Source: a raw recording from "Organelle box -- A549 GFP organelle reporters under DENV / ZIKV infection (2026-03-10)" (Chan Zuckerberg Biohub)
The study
Live human A549 lung adenocarcinoma cells, each well carrying one GFP-tagged organelle marker, were imaged in 3D every 6 h on a spinning-disk confocal in two uninfected wells, one Dengue-virus well and one Zika-virus well. The collection allows a marker to be compared across these conditions; nobody chose this recording for what it shows, and it may be uneventful.

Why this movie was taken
It is one uninfected control field, well B1. Left panel: GFP-tagged NPM1, a nucleolus marker, as the archive's maximum projection, which may not span the cells' whole depth. Right panel: the same field in label-free phase, one plane, reconstructed from brightfield. There are only 4 frames, at 0, 6, 12 and 18 h after the first; cells can move, divide or detach unseen between them. Scale 0.353 µm per pixel. Fluorescence is reduced in size and shown at fixed contrast with gamma 0.7; the brightest parts can saturate. Bleaching, drift and focus are uncorrected. Fields of one well may overlap and are not independent replicates. Virtual-stain channels are not shown.

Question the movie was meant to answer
Without virus, what do the NPM1 signal and the cells' number, shape and position look like over 18 h, as a baseline for the infected wells?

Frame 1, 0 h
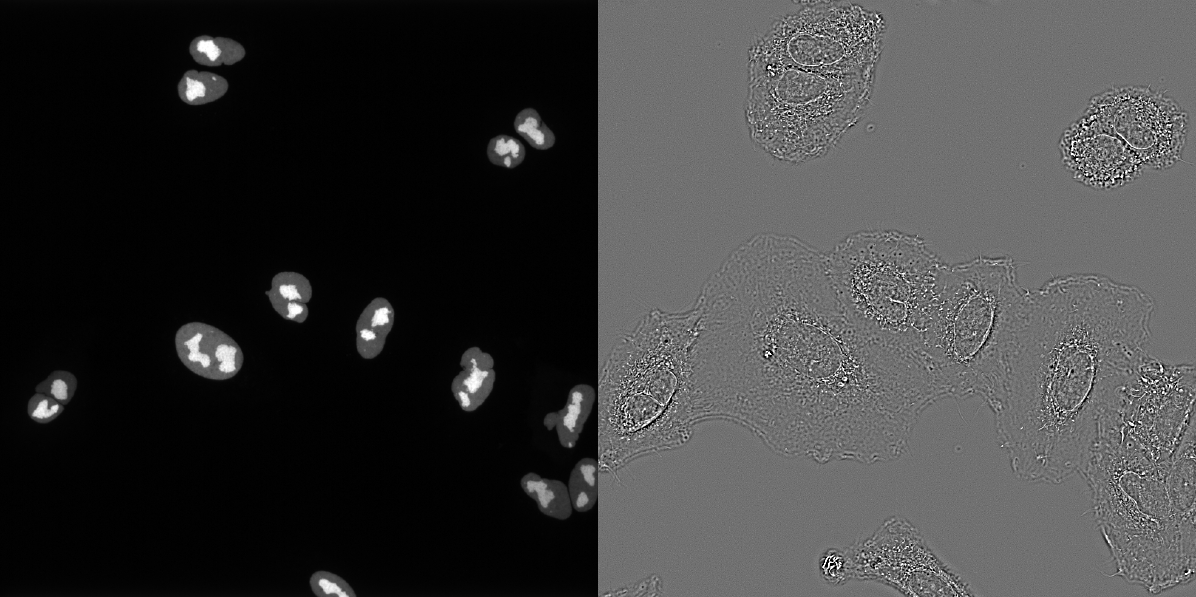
These A549 cells are in interphase and appear to be making ribosomes, the job of the nucleolus that GFP-NPM1 marks. NPM1 is a mainly nucleolar protein that, in other work, helps form the liquid-like outer granular component, where ribosomal subunits mature; it exchanges continuously with a dilute nucleoplasmic pool. Both pools show here: each of about 14 nuclei holds one to three bright, irregular nucleoli, typically five to six times brighter than the nucleoplasm, with little signal in the cytoplasm. Lobed nucleoli of this kind usually accompany active RNA polymerase I; in other human cells its inhibition shrinks and rounds nucleoli and releases granular-component protein (PMC10723795). No nucleus shows the dispersed NPM1 expected in mitosis, but one cell near the field's edge has a faint cytoplasmic haze around its budded nucleus, perhaps left from a recent division.

Several nuclei are notched or budded, and one very broad cell has an outsized nucleus, perhaps from extra genome copies, as is plausible in this aneuploid cancer line. The culture is sparse: spread cells touch in a chain across the field, with bare substrate around them. Two separate islands each hold a close pair of nuclei, perhaps daughters of recent divisions; a border between the topmost pair shows they are two cells. At the far left, two small abutting nuclei share one outline with no visible border, so that cell may be binucleate.

Without virus, the later frames will show how far growth, migration and division alone change these features, the baseline for judging Dengue and Zika effects.

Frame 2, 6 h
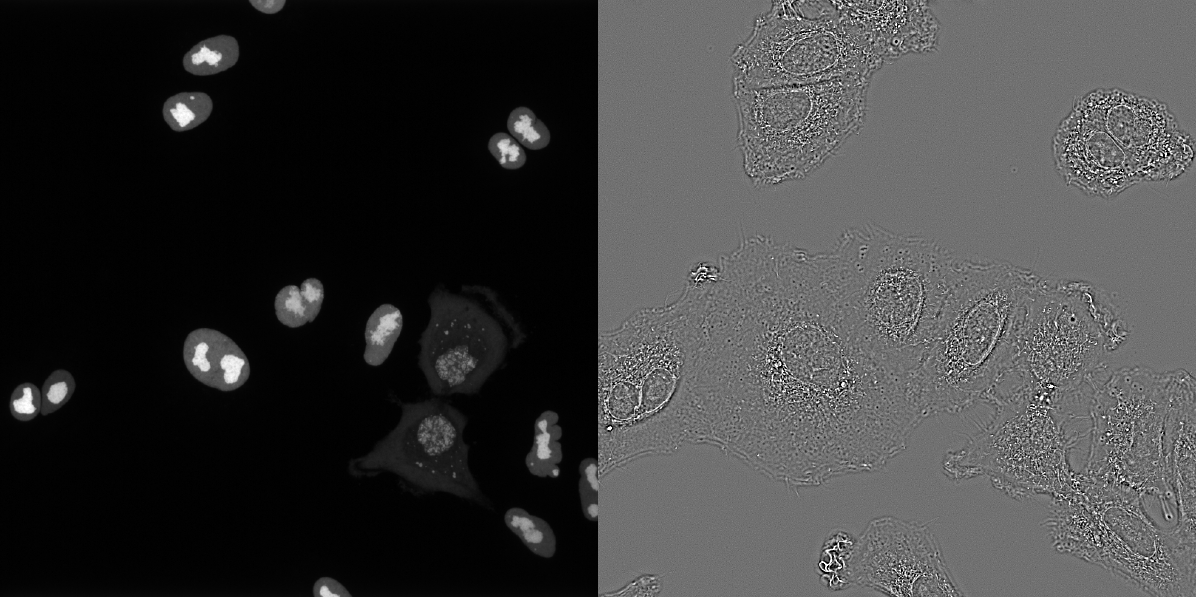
One cell has divided and its two daughters are rebuilding their nucleoli. The cell with the single lobed nucleus in the right half of the chain is gone, and two neighbouring, already re-spreading cells occupy its place. Each daughter nucleus holds NPM1 in many fine granules, with more in scattered cytoplasmic foci and a cytoplasmic haze. This fits late telophase to early G1. In other work, NPM1 stays in nucleolus-derived cytoplasmic foci into G1 while prenucleolar bodies form in the daughter nuclei (PMC3347620); mitosis itself fell between frames.

Most interphase cells keep compact nucleoli, but two chain neighbours, with the notched and the elongated nucleus, now hold NPM1 more loosely: their nucleoli have frayed edges, and nucleolar contrast over nucleoplasm falls from more than fivefold to three- to fourfold, while the nearby giant nucleus keeps its contrast. NPM1 leaves nucleoli in prophase (PMC3347620), so both may be nearing mitosis, though a drop in rRNA synthesis could look similar. In the elongated nucleus, two nucleoli also appear as one, probably by fusion, though rotation could superimpose them. The two far-left nuclei have grown and still share one outline, supporting a binucleate cell. The topmost pair has moved apart, each cell keeping its side of the border. A cell entering at the top edge has bright nucleoplasm and weakly contrasted nucleoli.

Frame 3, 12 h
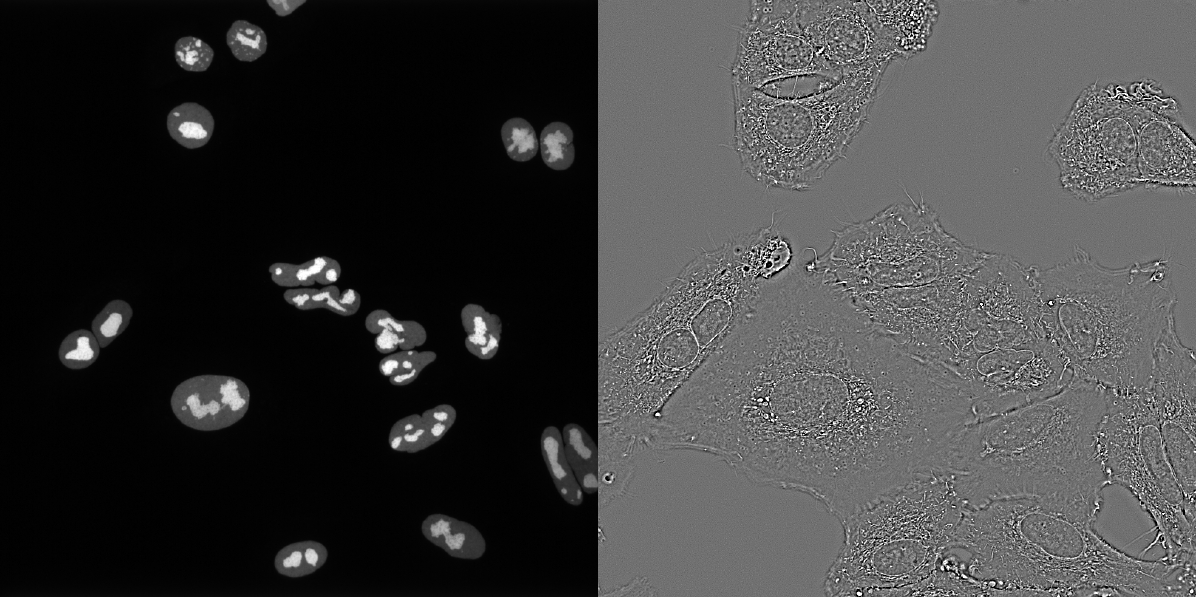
Three more cells have probably divided between frames: the upper cell of the top-left group, the cell with the notched nucleus and its neighbour with the elongated nucleus, each now replaced by two close nuclei. The last two had frayed, weakly contrasted nucleoli 6 h ago, which supports reading that state as preparation for mitosis. Visible nuclei, counting those cut by the edge, rise from 16 to 19. The top-left pair probably left mitosis last: its nuclei are small and round, NPM1 is still partly in small fragments, and a very faint cytoplasmic haze remains. The other two pairs already have compact but multiple nucleoli in irregular nuclei, as expected in G1 before further fusion.

The daughters seen at 6 h have finished relocating NPM1: their fine granules have become a few larger nucleoli, and the cytoplasmic foci and haze are gone. Prenucleolar material has probably been absorbed around active rDNA.

The far-left nuclei travelled together as their cell elongated, supporting a binucleate cell. The giant nucleus persists and has enlarged, its nucleoli more lobed, dimmer and nearly touching; both nuclei of the upper-right pair have also lost some nucleolar contrast. In the top-left group, a lens-shaped gap crossed by thin fibres has opened between the newly divided pair and their undivided neighbour. Mitotic rounding probably pulled the contact apart, so contacts loosen even without virus.

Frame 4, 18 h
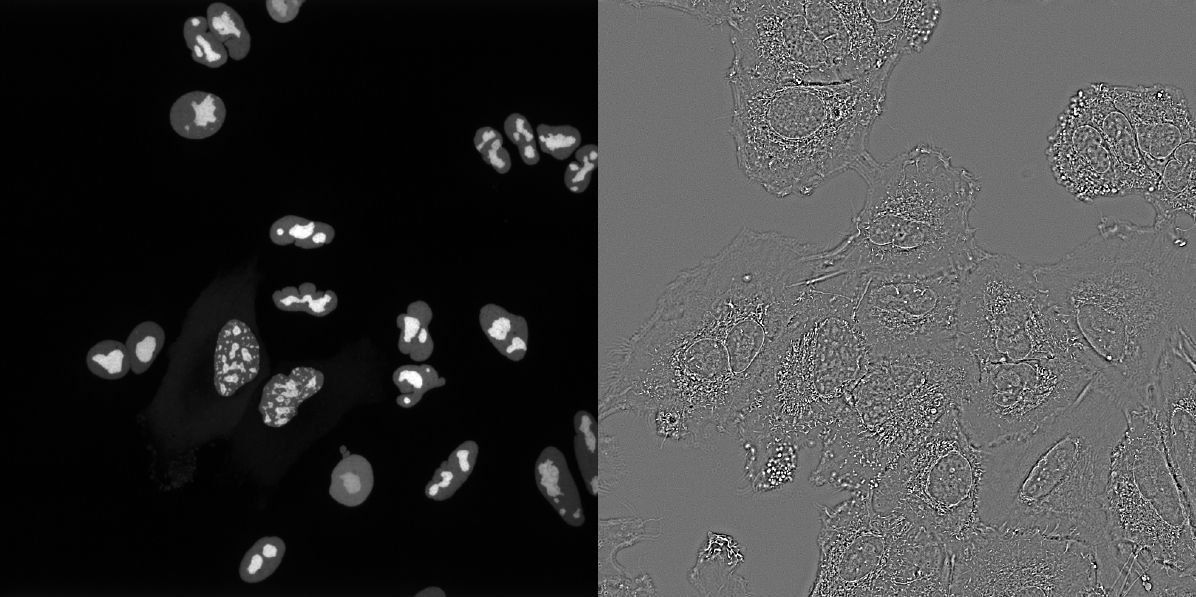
The giant cell has divided between frames, and its two daughters are rebuilding nucleoli in early G1. Each large nucleus holds NPM1 in coarse patches among many fine granules, with a faint cytoplasmic haze, so re-import and prenucleolar assembly are probably unfinished. Both daughter nuclei, about 300 and 340 µm² in projection, are larger than every other nucleus in view, which supports extra genome copies that did not prevent a two-way division.

Both cells of the upper-right pair have probably divided too: four small nuclei, separated by cell borders, replace two, with compact but still multiple nucleoli suggesting earlier exit from mitosis. The top-left daughters' fragments have consolidated.

One round nucleus stands out: its nucleoplasm is brighter, its single nucleolus only about twice as bright as the nucleoplasm instead of five to six times, and small NPM1-containing buds protrude. It probably belongs to a cell that migrated in, since the nearest candidate at 12 h had dim nucleoplasm and a matching dim nucleus now lies at the bottom edge. Prophase or nucleolar stress is possible, but a nucleus at the top edge has looked similar since 6 h, and in other uninfected fields such nuclei keep this state for 12 h or more and pass it to daughters. A stable difference between cells in how they partition tagged NPM1 is therefore more likely.

The lens-shaped gap has closed, and a migrating daughter now links the chain to the top-left group. Thus uninfected cells already show dispersed NPM1, odd nuclei and changing contacts, so these alone cannot indicate infection.

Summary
These uninfected A549 cells keep making ribosome factories, take them apart to divide, and rebuild them in each daughter. In interphase, NPM1 sits in one to a few bright, lobed nucleoli, typically five to six times brighter than the nucleoplasm, the state of most nuclei at every time. At 6 h two new daughters carry NPM1 in fine nuclear granules, cytoplasmic foci and a cytoplasmic haze; by 12 h it is back in a few larger nucleoli. Two other cells at 6 h have frayed nucleoli with reduced contrast, and both had probably divided by 12 h, as had a third cell. By 18 h the giant cell and probably both upper-right cells had too, the giant's daughters still holding granular NPM1. In other work, NPM1 leaves nucleoli in prophase and returns through cytoplasmic foci and prenucleolar bodies (PMC3347620); the intermediates seen here fit that, but no mitosis was caught. Meanwhile cells spread and migrated: the sparse chain became a more continuous sheet, a gap beside newly divided top-left daughters opened by 12 h and closed by 18 h, and a daughter bridged the two groups.

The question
Partly answered. Without virus, NPM1 stays mainly nucleolar; clear cytoplasmic signal appears only in recent daughters (6 and 18 h), with a fainter haze in one cell at 0 h and in new daughters at 12 h. Visible nuclei, counting those at the edges, rise from about 14 to 16, 19 and 23, through roughly seven inferred divisions plus cells entering the field. Cells remain flat and attached, with changing outlines and contacts; no clear death is seen, although small refractile bodies of unknown origin appear. All four frames show the baseline; 6 and 18 h show its mitotic variation most clearly. Nuclei with weak nucleolar contrast are also part of the baseline: few here, they are common in three other uninfected fields. 6 h gaps hide mitoses and make identities uncertain, and uncorrected bleaching and saturation prevent firm claims about NPM1 amount.

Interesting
1. The apparent binucleate cell at the far left moves but does not divide in 18 h, while the giant cell does. Its nuclei start among the smallest and grow by about 70% in projected area, so it is probably growing and not yet due to divide. A p53-dependent arrest of tetraploid cells has been proposed (PMC4224386) but is disputed (PMC554097). Confidence: moderate for binucleation, low for arrest. Test: membrane label, DNA content, p21 and EdU, with longer imaging.

2. The round nucleus at 18 h has bright nucleoplasm, a weakly contrasted nucleolus and NPM1-containing buds. Nuclei with this contrast persist for 12 h or more and reappear in both daughters in other uninfected fields, so a stable cell-to-cell difference, perhaps in tag expression or NPM1 partitioning, explains it better than prophase or acute stress. Confidence: high that it differs, moderate for a stable state. Test: total NPM1 and tag genotyping per cell, 5-ethynyl-uridine for rRNA synthesis, and 5-minute imaging with a DNA marker.

3. Several probable daughters at 12 and 18 h have lobed or tailed nuclei. Chromosome segregation errors, a still-remodelling envelope or crowding by neighbours could each cause this. Confidence: moderate on shape, low on cause. Test: track H2B and lamin through division, and score bridges and micronuclei.

